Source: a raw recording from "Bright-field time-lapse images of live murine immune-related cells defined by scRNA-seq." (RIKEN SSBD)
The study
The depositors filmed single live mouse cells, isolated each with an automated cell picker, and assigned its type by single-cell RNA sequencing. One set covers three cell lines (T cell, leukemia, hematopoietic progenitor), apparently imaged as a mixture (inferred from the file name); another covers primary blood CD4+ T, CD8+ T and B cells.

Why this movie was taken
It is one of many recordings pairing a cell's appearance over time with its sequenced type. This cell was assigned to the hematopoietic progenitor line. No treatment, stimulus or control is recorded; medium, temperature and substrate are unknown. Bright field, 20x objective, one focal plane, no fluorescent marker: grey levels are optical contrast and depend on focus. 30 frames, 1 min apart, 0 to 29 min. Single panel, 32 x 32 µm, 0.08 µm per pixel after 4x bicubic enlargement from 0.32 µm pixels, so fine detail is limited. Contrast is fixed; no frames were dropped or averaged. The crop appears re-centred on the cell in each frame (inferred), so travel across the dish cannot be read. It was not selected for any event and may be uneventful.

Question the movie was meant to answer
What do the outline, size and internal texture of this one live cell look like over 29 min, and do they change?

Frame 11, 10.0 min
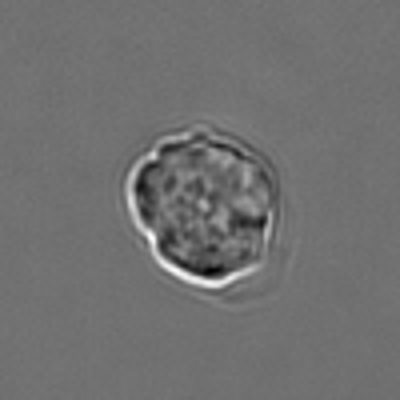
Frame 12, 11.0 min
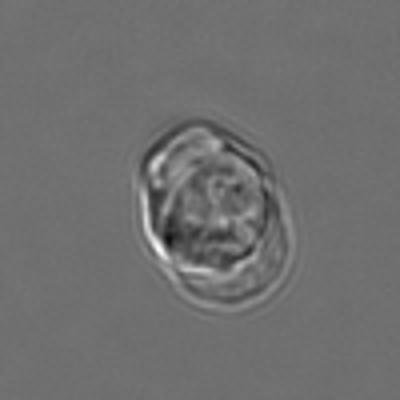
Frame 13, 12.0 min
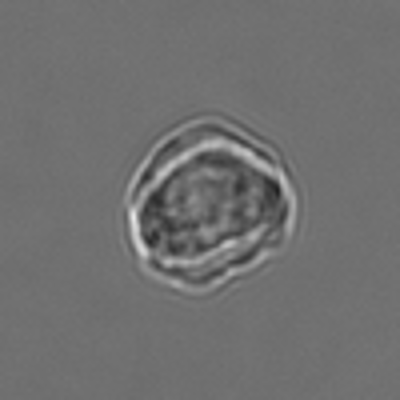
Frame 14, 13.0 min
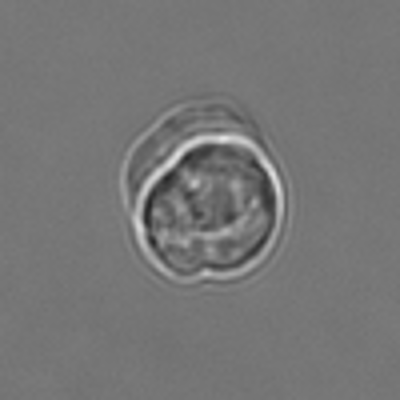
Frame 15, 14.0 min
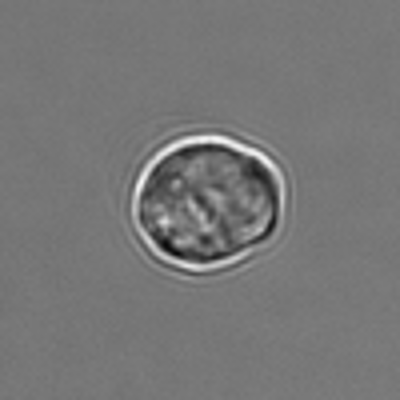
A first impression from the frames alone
Opposite rims have matching offsets, as if two complete outlines overlap. By eye, each extra rim outside one flank has a partner line inside the opposite flank at about the same distance: roughly 2.5 and 2.7 µm at 11 min, about 2 µm on both sides at 12 min, and about 3 µm at 13 min, where the internal arc looks like the lower border of an oval whose upper border is the sheet's rim. The lines can therefore be joined into two similar ovals shifted along nearly the same axis. Two independent protrusions need not match like this. Possible causes are a thick or tilted cell whose upper and lower rims are offset, a granular body moving within a larger membrane envelope, a thin second body or membrane ghost overlapping the cell, or an image recorded while the cell shifted. The opposite edge contrast of the two rims at 11 min argues against a simple double image and suggests different heights. This offers a single explanation for the lobes, the cap arc and the 13 min internal arc.

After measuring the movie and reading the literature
Paired edge lines around a briefly spreading cell
In 3 of 30 frames one blood progenitor cell shows extra edge lines on two opposite sides at roughly equal spacing, but equal spacing also occurs by chance in other frames, and short-lived thin flaps around one cell explain the lines at least as well as two overlapping outlines.

What cannot be tested comes first: there is no focus series, membrane label or exposure record, so the height and nature of the extra lines are inferred. The one test of 'matching' that could be run went against it being remarkable.

In 3 of 30 frames (11-13 min) this single hematopoietic progenitor cell shows lines outside one flank and inside the other. The reader's spacing is roughly right. With no hand-set windows the two flanks give 2.5 and 3.0, 2.0 and 2.3, 3.0 and 3.3 µm. The shifts point in nearly opposite directions in all three frames, on windows placed by hand.

But a similar match is common. Among 177 other frames, the best opposite pair differs by a median of 0.56 µm, with a lower quartile of 0.24; ours differ by 0.56, 0.32 and 0.24. Many of those comparison lines are texture, so this weakens the argument rather than refuting it. Two ovals of near-normal body area can be drawn, yet joining inner with inner and outer with outer fits equally well, and brightness does not group the lines into two ovals.

The time course is more informative. Covered area climbs from 145 to 175 µm² and drops to 143 one minute later, against a median of 138. A faint SE sheet exists at 10 min and a faint NW halo at 14 min, without obvious partners. One of five other cells shows a one-sided faint sheet; none shows the paired pattern in any of its 30 frames.

I favour transient thin protrusions on one cell (about 60%), with a tilted cell next (about 22%). Against my reading: shift directions agree in three frames, oval areas suit a tilted body, texture in the lobes is clearly smooth only at 13 min, and the 13 min internal arc is unassigned.

Could the recording have produced it? The movie is one focal plane, enlarged fourfold, re-centred, with no frames averaged. Enlargement and re-centring cannot add a second rim. Projection of rims at different heights could, which is the tilted-cell rival. Movement during exposure could too: texture correlation is above its null at 12 min (0.26 vs 0.21), ambiguous at 11 min, and low at 13 min. Reversed edge contrast and unequal rims make it unlikely.

The nearest opened paper describes thin lamellar sheets on neutrophil-like cells that are hard to recognise in 2D. What is left as new is a geometric description of one cell; no claim is made for the cell line.

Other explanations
1. Tilted or thick single cell with offset rims, about 22%. For: antiparallel shifts, A and B near body area, reversed edge contrast at 11 min. Against: covered area rises then falls within a minute, unequal rim brightness within a putative oval, smooth sheet at 13 min. Needs a focus series; cannot be run.
2. Dense body moving inside a larger envelope or circumferential bleb, about 10%. For: at 12 min both inner lines are strong and both outer lines weak. Against: at 13 min the strong rim includes the SE outer line. Needs a membrane marker; cannot be run.
3. Thin second body or membrane ghost, about 4%. For: extra area. Against: nothing separate seen at 9 or 14 min; 1 min sampling could miss it.
4. Double image from movement during exposure, about 3%. Texture correlation at the predicted offset is 0.21, 0.26, 0.09. Null 95th percentile 0.27, 0.21, 0.26, with 7, 1 and 14 of 27 null frames as high; so 12 min is above its null, which favours this rival. Synthetic 50:50 doubles: medians 0.32, 0.35, 0.32, 5th percentiles 0.19, 0.21, 0.22; 75:25 doubles: 5th percentiles 0.11, 0.10, 0.08. Only 13 min speaks against an equal double; an unequal one is not excluded by this test. Reversed contrast and rims of unequal strength argue against it. Exposure metadata are absent.
Remainder (about 1%): other.

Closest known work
Nearest: PMC5614560 (passages opened). Neutrophil-like HL-60 cells make free-standing thin (<0.75 µm) lamellar sheets and rosettes that are not easily identified in two-dimensional projections; similar protrusions in fixed Jurkat cells. Same kind: thin sheets on blood-lineage cells, ambiguous in 2D. Differs: lattice light sheet, crawling cells. Left as new: only a description of matched-looking line pairs in bright field in one progenitor cell.
PMC4552846 (passages opened): human leukocytes extend lamellipodia and occasional blebs (untreated 0.4 per 5 min). Differs: microsurgery, DIC, neutrophils.
PMC4773234 (abstract opening only): mesenchymal precursors combine lamellipodia and blebs.
PMC8042924 (abstract opening only): Rac1-driven lamellar ruffles.
PMC11081631 (passages opened): related picking method only.

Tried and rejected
- Interior autocorrelation with free peak search: peaks overlapped those of synthetic doubles; replaced by correlation at the predicted offset.
- Two-oval vs inner/outer ellipse fits: equal residuals; fits to two arcs are poorly constrained.
- Interior-arc score: null near ceiling, not discriminating.
- Weak-rim detector: flagged many frames, including T cells with low-contrast rims; not used for counts.
- Blind opposite-gap test: recovers the lines but does not mark these frames as unusual in gap match.
- Literature on defocus double contours: nothing relevant.

